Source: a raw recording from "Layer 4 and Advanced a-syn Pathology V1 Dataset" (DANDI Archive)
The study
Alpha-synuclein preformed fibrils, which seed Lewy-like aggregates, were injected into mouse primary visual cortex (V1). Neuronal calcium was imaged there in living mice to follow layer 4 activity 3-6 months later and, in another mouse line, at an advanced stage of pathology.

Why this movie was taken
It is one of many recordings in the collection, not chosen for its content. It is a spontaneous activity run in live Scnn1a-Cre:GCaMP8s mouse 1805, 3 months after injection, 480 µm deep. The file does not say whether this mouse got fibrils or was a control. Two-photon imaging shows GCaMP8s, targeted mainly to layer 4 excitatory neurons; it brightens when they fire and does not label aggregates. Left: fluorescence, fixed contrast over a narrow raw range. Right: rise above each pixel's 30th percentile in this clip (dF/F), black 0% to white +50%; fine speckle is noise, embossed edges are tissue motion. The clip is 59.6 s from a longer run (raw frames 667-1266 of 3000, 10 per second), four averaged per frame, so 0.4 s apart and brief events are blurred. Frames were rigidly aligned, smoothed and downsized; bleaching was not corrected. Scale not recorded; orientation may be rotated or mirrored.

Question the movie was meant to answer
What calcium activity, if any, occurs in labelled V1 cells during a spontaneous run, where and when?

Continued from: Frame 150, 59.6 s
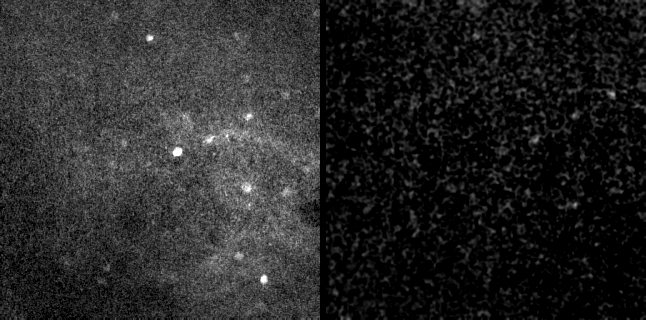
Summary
Layer 4 excitatory neurons of V1 receive thalamic input and pass it through recurrent connections to layer 2/3. Their spikes admit calcium, which GCaMP8s reports until pumps and exchangers remove it. Without a stimulus, labelled cells here were mostly quiet, with sparse candidate events at different times. The patch cell gave the most: near 14.8-15.2 s, 18.8-21.6 s, 31.6 s, 39.6-42.4 s (its strongest, about 50% at 41.2 s), 52.8 s, 54.4 s and 56.8 s. The central cell probably burst at 8.0-9.2 s and again near 31.2-32.0 s. The nearer small cell beside it rose at 32.8-34.0 s and more weakly at 58.0 s. The small cell below the patch was raised at 6.0-8.0 s and near 19 s. The lower bright cell's long rise, 8.8-13.6 s, went with a change in the surrounding neuropil pattern and a sideways displacement, so it is poor evidence of firing. From about 22 to 30 s the plane drifted again and several cells dimmed together. Diffuse signal rose and fell across the field several times, most strongly at 5.6-8.0 s. Movement shaped many changes, so individual bursts remain probable at best. No clear population burst occurred; several structures peaked together at 42.8 s as the background rose, but the patch cell was falling then.

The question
Partly answered. Sparse, mostly asynchronous calcium activity probably occurs in a few labelled somata. The best case is the patch cell at 39.6-42.4 s, when the surrounding tissue pattern was steady; its events at 18.8-21.6, 54.4 and 56.8 s are next. The central cell at 8.0-9.2 s has a convincing whole-soma rise, but its decline to baseline by 11.6 s overlaps tissue movement. The nearer small cell beside it at 33.2 s is a weaker case. At 13.6, 18.0 and 24.0 s the field is nearly quiet, though at 24.0 s several somata lie out of focus. Depth movement is not excluded for any single event. Spike counts, event rates and any effect of alpha-synuclein cannot be determined from this clip.

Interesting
1. The central and lower bright somata stay bright with few convincing events. This could mean strong expression, high resting calcium or poor health. The persistent brightness is clear; its cause is unknown. A calcium-insensitive red marker, lifetime imaging of a suitable calcium sensor, and later histology for cell health and aggregates would help separate these.

2. The lower bright cell's rise lasts several seconds, whereas GCaMP8s signals in mouse V1 halve within about 0.7 s even in the slowest cells reported (PMC10060165). A long spike train could sustain it, but the neuropil around it changes and returns in step with the cell, so a depth shift is the simpler account. Confidence that movement contributes is fairly high; whether the cell also fired is open. Faster volumetric imaging, with targeted electrical recording of spikes, would test this.

3. Diffuse signal rises and collapses across the field, notably at 5.6-8.4, 16.4-18.0 and 34.8-36.8 s, by up to roughly 10%. It could be shared neuropil input tied to arousal, or brain movement during behaviour; a periodic detector pattern overlaps the first. Calcium-insensitive GFP in mouse V1 also shifts with running and vessel dilation, but by only about 1% on average (PMC12119086), so blood flow alone is doubtful. The changes are clear, but a neural origin is not shown. Recording pupil and locomotion alongside a static red reference and depth-tracked imaging would separate these.

